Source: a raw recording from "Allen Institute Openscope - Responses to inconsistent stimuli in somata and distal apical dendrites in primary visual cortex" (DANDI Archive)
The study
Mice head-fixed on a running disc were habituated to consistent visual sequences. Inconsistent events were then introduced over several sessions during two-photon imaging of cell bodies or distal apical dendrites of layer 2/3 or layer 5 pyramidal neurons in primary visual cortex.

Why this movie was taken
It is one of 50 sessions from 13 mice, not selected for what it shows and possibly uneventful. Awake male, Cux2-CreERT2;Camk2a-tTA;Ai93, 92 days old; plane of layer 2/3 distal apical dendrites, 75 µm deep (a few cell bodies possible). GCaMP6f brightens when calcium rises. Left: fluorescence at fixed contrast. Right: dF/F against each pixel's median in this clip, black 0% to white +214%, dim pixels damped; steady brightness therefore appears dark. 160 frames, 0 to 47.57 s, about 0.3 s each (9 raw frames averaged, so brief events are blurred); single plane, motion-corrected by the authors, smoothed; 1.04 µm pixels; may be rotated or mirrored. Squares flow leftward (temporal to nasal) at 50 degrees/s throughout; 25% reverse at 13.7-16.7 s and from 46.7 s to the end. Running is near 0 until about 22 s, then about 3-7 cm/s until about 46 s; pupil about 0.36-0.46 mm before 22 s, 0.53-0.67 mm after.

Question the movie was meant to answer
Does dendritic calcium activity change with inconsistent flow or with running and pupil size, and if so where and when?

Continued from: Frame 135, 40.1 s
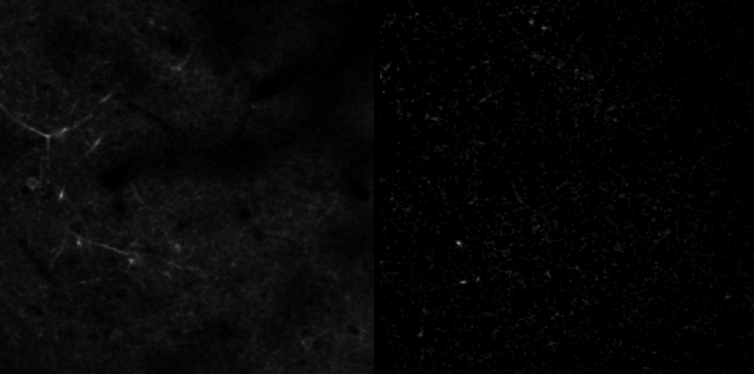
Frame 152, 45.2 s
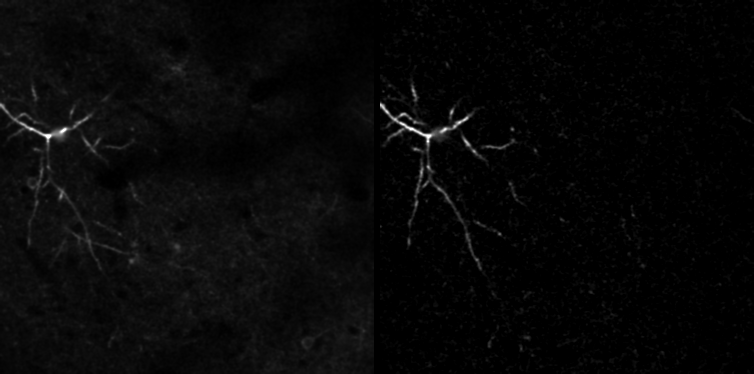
The forked neuron fires its first large tuft-wide event since about 29 s, after a stretch in which the second neuron was the most active. At 45.2 s its junction, arms, trunk glow and thin daughters are strongly elevated, while both the second hub and the upper group are quiet. This probably reflects a spike burst or regenerative tuft spike. Flow is consistent, so no violation is needed.

Before this, the second tuft fires repeatedly. At 40.4 s its hub, short branches and long thin branch are all strongly elevated; the branches clear by 41.0 s, rise moderately at 41.6 s, and are fully recruited again at 42.8 s. After each event the hub outlasts the branches, staying bright to 43.7 s, again as expected if thin dendrites clear calcium faster. At 41.9 s the rounded profile just above it lights with its own branches, strengthening the case for a neighbouring neuron; it could be a trunk or a small cell body. Lower-field dendrites fire at 41.6 and 42.5 s.

At 44.0–44.3 s the upper group fires strongly without the forked junction, again supporting separate cells. Running continues throughout, so it does not synchronise these tufts, although the second one fires often during it.

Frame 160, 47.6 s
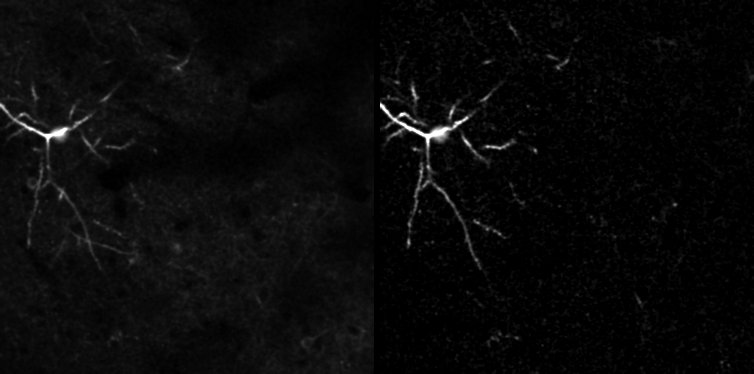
The forked neuron fires another tuft-wide event about 0.6 s after a quarter of the squares reverse again, close to its 0.7 s delay in the first violation. Its previous event is still growing at 45.5–45.8 s, probably from continued spiking, and then clears: thin daughters fade through 46.1 s, leaving mainly the junction, trunk glow and a trace of one arm at 46.7 s. By 47.3 s junction, arms and daughters are all strongly elevated, and the trunk glow strengthens further at 47.6 s.

The repeated delay strengthens the case for a violation response, but two trials, a similar event 2 s earlier under consistent flow, and running ending near 46 s leave chance or a behavioural change possible. The second hub stays quiet, though the clip ends before its earlier 1 s delay.

Long branches in the opposite lower field appear at 47.3 s and mostly vanish by 47.6 s, so either a brief calcium event or a depth shift as running ends is plausible. The upper group, with its V-shaped branch point and outer segment, lights at 47.6 s, after the forked neuron. The separate three-way branch point that led in the first violation stays quiet, so the two violations do not recruit the same set of neurons.

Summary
Layer 2/3 pyramidal neurons extend apical tufts toward layer 1, where feedback and neuromodulatory inputs meet back-propagating somatic spikes. Calcium entering during such spikes or regenerative dendritic spikes brightens GCaMP6f.

Activity here was sparse and changed from neuron to neuron. The forked neuron's junction, arms and distant daughter branches rose together around 10.8, 14.4, 22.1, 29.0, 45.2–45.8 and 47.3–47.6 s, with smaller events at 16.5 and 36.5 s. The second tuft fired at 5.4, 10.8, 15.0, 21.2, 23.0, 27.5, 28.7, 30.8, 32.0, 39.5, 40.4 and 42.8 s, with weaker events between. An upper group with a V-shaped branch point fired mostly without the forked junction, including at 1.8, 7.2, 31.4, 34.7, 38.9 and 44.3 s. Other tufts fired more rarely.

Tuft-wide recruitment fits spike bursts or regenerative tuft spikes; calcium alone cannot separate them. Thin branches usually dimmed within about a second, before junctions and presumed trunks, probably because they clear calcium faster. Silence and activity alternated in every condition.

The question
Partly. The forked neuron fired about 0.7 s into the first violation (beginning at 14.1 s, strong at 14.4 s), weakly at 16.5 s, and about 0.6 s into the second (47.3–47.6 s). When its trace was shifted in time around the clip, about 4% of shifts gave as much signal inside the violations; several cells were examined, so this is weak evidence. The second tuft fired at 14.7–15.0 s, and another neuron's compact spot and fine branches at 15.0 and 16.5 s. All three also fired under consistent flow. Field-wide activity did not clearly rise during the violation in two comparison recordings: this mouse at rest in its next deposited session, and another mouse running. Two violations, one cut short, cannot exclude chance.

With running and a wide pupil, the second tuft fired more often: about 12 events in 24 s, against 4 in the 22 s before, although time-shifting its trace shows this could still be chance (about 6% of shifts). The forked neuron changed little. Both tufts fired near running onset (22.1–23.0 s), but the second had already fired at 21.2 s, and both fell quiet while running continued (26.3 s). Running and pupil size rose together, so their effects cannot be separated. Neither produced a sustained, field-wide increase. Depth shifts could still affect the faintest processes.

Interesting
1. The forked and second tufts sometimes fired together or in close succession, but the second often fired alone (5.4, 21.2, 40.4 and 42.8 s) and they diverged at 29.0–29.6 s. They may share some input while each follows its own drive. I am fairly sure of the divergence, less sure of shared input. Lagged correlations over the full session, tested against shuffled event times, would help.

2. Large forked-neuron events recruited largely the same branches, but the smaller ones at 16.5 and 36.5 s barely reached one long daughter. Global spikes may dominate tuft calcium in this cell, with weak ones attenuating in some branches. In layer 2/3 cells, back-propagating spikes can fail to evoke calcium in particular branches (PMC8979587), and in layer 5 tufts of this cortex only about 3% of transients were branch-specific (PMC6974354). Confidence is moderate, because averaging and damping could hide small signals. Fast imaging of soma and tuft together, with NMDA-receptor block, would test it.

3. A small three-way branch point, distinct from the nearby V-shaped one, had its strongest event just after the first violation began (13.8–14.1 s), with weaker ones later under consistent flow. It stayed quiet in the 0.9 s of the second violation. One neuron may have responded once, but confidence is low. Many repeated violations, using unaveraged frames and volumetric imaging to control for depth, would show whether it responds reliably.

